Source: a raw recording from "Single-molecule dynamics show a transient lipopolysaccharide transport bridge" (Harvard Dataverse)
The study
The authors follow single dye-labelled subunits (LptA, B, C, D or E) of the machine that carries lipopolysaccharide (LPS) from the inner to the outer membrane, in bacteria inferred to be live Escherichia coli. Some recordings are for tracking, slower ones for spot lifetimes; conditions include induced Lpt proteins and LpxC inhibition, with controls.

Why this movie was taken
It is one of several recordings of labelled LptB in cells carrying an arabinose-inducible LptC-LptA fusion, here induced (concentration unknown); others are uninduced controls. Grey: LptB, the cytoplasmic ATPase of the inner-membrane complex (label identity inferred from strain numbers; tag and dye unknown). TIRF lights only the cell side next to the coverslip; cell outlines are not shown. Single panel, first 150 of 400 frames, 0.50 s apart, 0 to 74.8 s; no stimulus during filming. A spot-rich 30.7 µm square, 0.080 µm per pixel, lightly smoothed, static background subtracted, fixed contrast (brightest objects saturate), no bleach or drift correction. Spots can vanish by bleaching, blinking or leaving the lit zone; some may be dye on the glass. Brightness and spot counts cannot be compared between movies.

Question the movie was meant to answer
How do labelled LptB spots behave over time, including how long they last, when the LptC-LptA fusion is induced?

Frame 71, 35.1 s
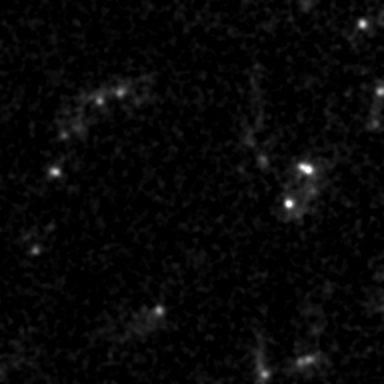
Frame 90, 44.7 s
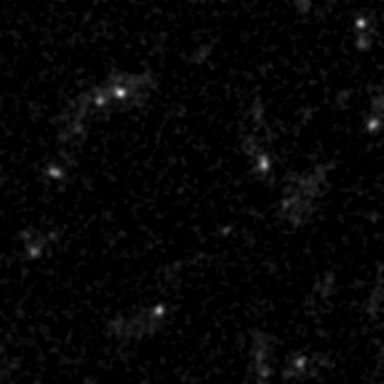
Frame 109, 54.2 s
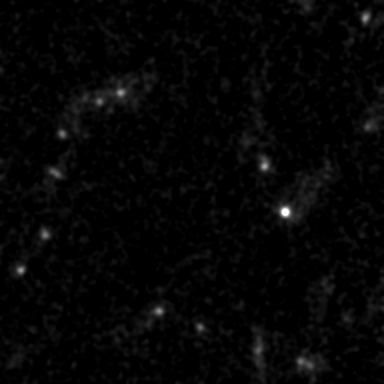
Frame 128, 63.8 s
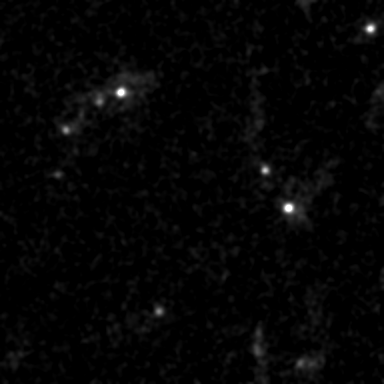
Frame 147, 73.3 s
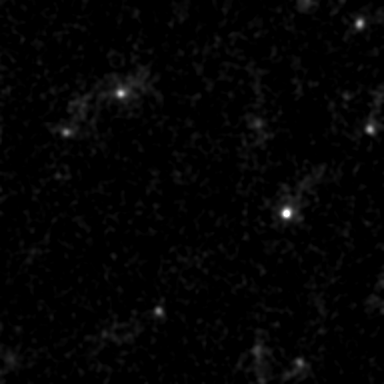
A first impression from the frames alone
One LptB focus grows brighter while most others are lost, and wanders near the cell end. This site is weak at 28.6 s, climbs over about 2 s to saturation at 35.1 s, is nearly lost at 44.7 s, saturates again by 49 s and is the brightest object at the end, when most clear LptB spots have gone. Its position moves outward by about 0.7 µm between 35 and 53 s, steps back about 0.4 µm near 60.5 s and returns by about 67 s, while the lower-left LptB stays within 0.05 µm. Net gain under continuous exposure is opposite to bleaching. LptB gathering into a small, weakly confined assembly is one guess; overlapping dyes recovering at close sites is another.

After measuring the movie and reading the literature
A late-brightening LptB spot drifts slowly in cell
One glowing spot of the LPS-transport protein LptB dims, then returns to about its earlier brightness and wanders slowly in its cell, which fits one small particle going in and out of view or its dye recovering better than new protein gathering there, although the cause was not tested.

What could not be tested comes first: the cause of the brightening. That needs bleach steps from later frames, depth, a cell outline and a second Lpt label, none available. This is one event in one cell.

LptB is the ATPase of the inner-membrane LPS exporter. Most labelled spots vanish over 75 s here, while one near the end of a broad cell becomes the brightest left (331 against 220 for the next). Is protein gathering there?

The event is real. With saturated pixels left out, amplitude climbs from about 30 to 376 between frames 66 and 74, declines, is almost gone at frames 89-90, and exceeds 300 again by frame 99. The fit recovers known amplitudes from synthetic clipped spots. The two maxima agree (347 and 332) and the second stays level for 26 s, so this is a return, not accumulation.

The spot moves 0.8 um, hops 0.32 um in one frame and returns, while three of three fixed spots scatter by 0.02-0.04 um. Its width matches static spots and its path is continuous, which refutes dyes switching at two fixed sites. Diffusion is about 0.004 um2/s. Simulation makes confinement within 0.3 um unlikely but cannot separate 0.45 um from free motion. The hop is too large for that diffusion; a partial cell movement is not excluded.

How unusual is it? Dip and recovery is common: 6 of 14 other bright sites here and 28 of 78 in five other movies. Rising late is not: 6 of 78, all in the two uninduced movies. The full combination appears in 0 of 5. So there is no sign that induction causes it, but groups are too small to compare.

My reading (inference, about 70%) is one slowly wandering LptB-bearing particle, of one or a few dyes, whose visibility changes through depth or dye dark states. Against it stand its unusual brightness, the hop, and two brightness levels seen at one lateral position. Gathering (about 12%) is disfavoured: as the spot gained, the rest of the cell did not lose light at either rise. Recruitment from dark or unlit molecules remains possible.

The nearest paper I opened found stationary AcrB foci in E. coli with TolC and mobile ones without; this focus lies between, but protein and time scale differ. Spontaneous reactivation of rhodamine-type dyes is published; the dye here is unknown. The source paper could not be opened. Smoothing, background and clipping cannot create the motion or the return; the crop, the 150-frame excerpt and choosing one striking spot limit its weight.

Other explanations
(a) LptB gathering into an assembly: about 12%. For: graded rise, high final level, possibly more than one dye. Against: near-total loss between the rises, the same level again, no growth over 26 s. Transfer test: as the spot gained 11990, the rest of the cell box changed by +4119 (control windows -2006 +- 4578); at the first rise it changed by +7883. Visible local transfer would have lowered it. This does not exclude recruitment from unlit or dark molecules.
(b) Dyes recovering at two or more fixed sites: about 3%; continuous intermediate positions at one brightness and width refute it as stated.
(c) Movement of the cell end with the particle attached: about 10%, mainly for the hop. Haze registration across f121/122 gave (1.5,-0.5) px against a target move of about (3,-4); an injected (3,-4) was read as (4.5,-4.5), so a full rigid shift is unlikely and a partial one possible.
(d) Aggregate or debris at the surface: about 5%; it overlaps cell haze, but there is no membrane channel.
(e) Processing: no projection or time averaging is involved. Light smoothing, 2x enlargement and a single static background cannot make one spot rise, fall and move while three fixed spots do not. Clipping hides true peak height; fits recover it on synthetic spots only. The crop and first-150-frame excerpt hide what follows, and picking one striking spot from 15 bright sites is a selection effect. No repeated frames.

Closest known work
PMC4768149 (opened, passages read), the nearest: AcrB-GFP TIRF in E. coli; foci stationary (D about 7e-4 um2/s) when TolC is present and mobile (3.5e-2) without it; up to three-step bleaching. Same: trans-envelope transporter foci that are fixed or mobile. Differs: other protein, 33 ms frames; this focus (0.004) lies between. Left as new: only one LptB focus of intermediate mobility with a reversible late brightening.
PMC5147803 (opened, passages read): TonB and FepA confined to about 0.2-0.3 um. Differs: this focus explores more than 0.3 um in radius, though looser confinement is not excluded.
PMC9531946 (opened, passages read): rhodamine-type dyes enter dark states and reactivate spontaneously at a low rate. Same kind of mechanism; differs: mammalian cells; the dye here is unknown.
PMC10842706 (source): could not be opened.

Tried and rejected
My first fit window was misplaced (discarded); reference positions in a check were wrong and replaced by auto-detected fixed spots. I withdraw two claims from my first draft: 'unconfined up to 10 s' (0.45 um confinement fits too) and 'late bright spots are ordinary' (6 of 78 sites; only dip and recovery is common). My first draft's late tracks in no25 lie in crowded bright cells and may be linking breaks; they are not counted as matches. The site test follows the local maximum, so a neighbour drifting in can count as a recovery, and it clips at 255. Hops of 0.3 um or more occur in 11 of 39 long bright tracks over six movies, but were not checked for linking errors. Haze registration f66-76 vs f104-112 hit its search limit and was not used. Dye counting was inconclusive. Induced and uninduced were not compared statistically.

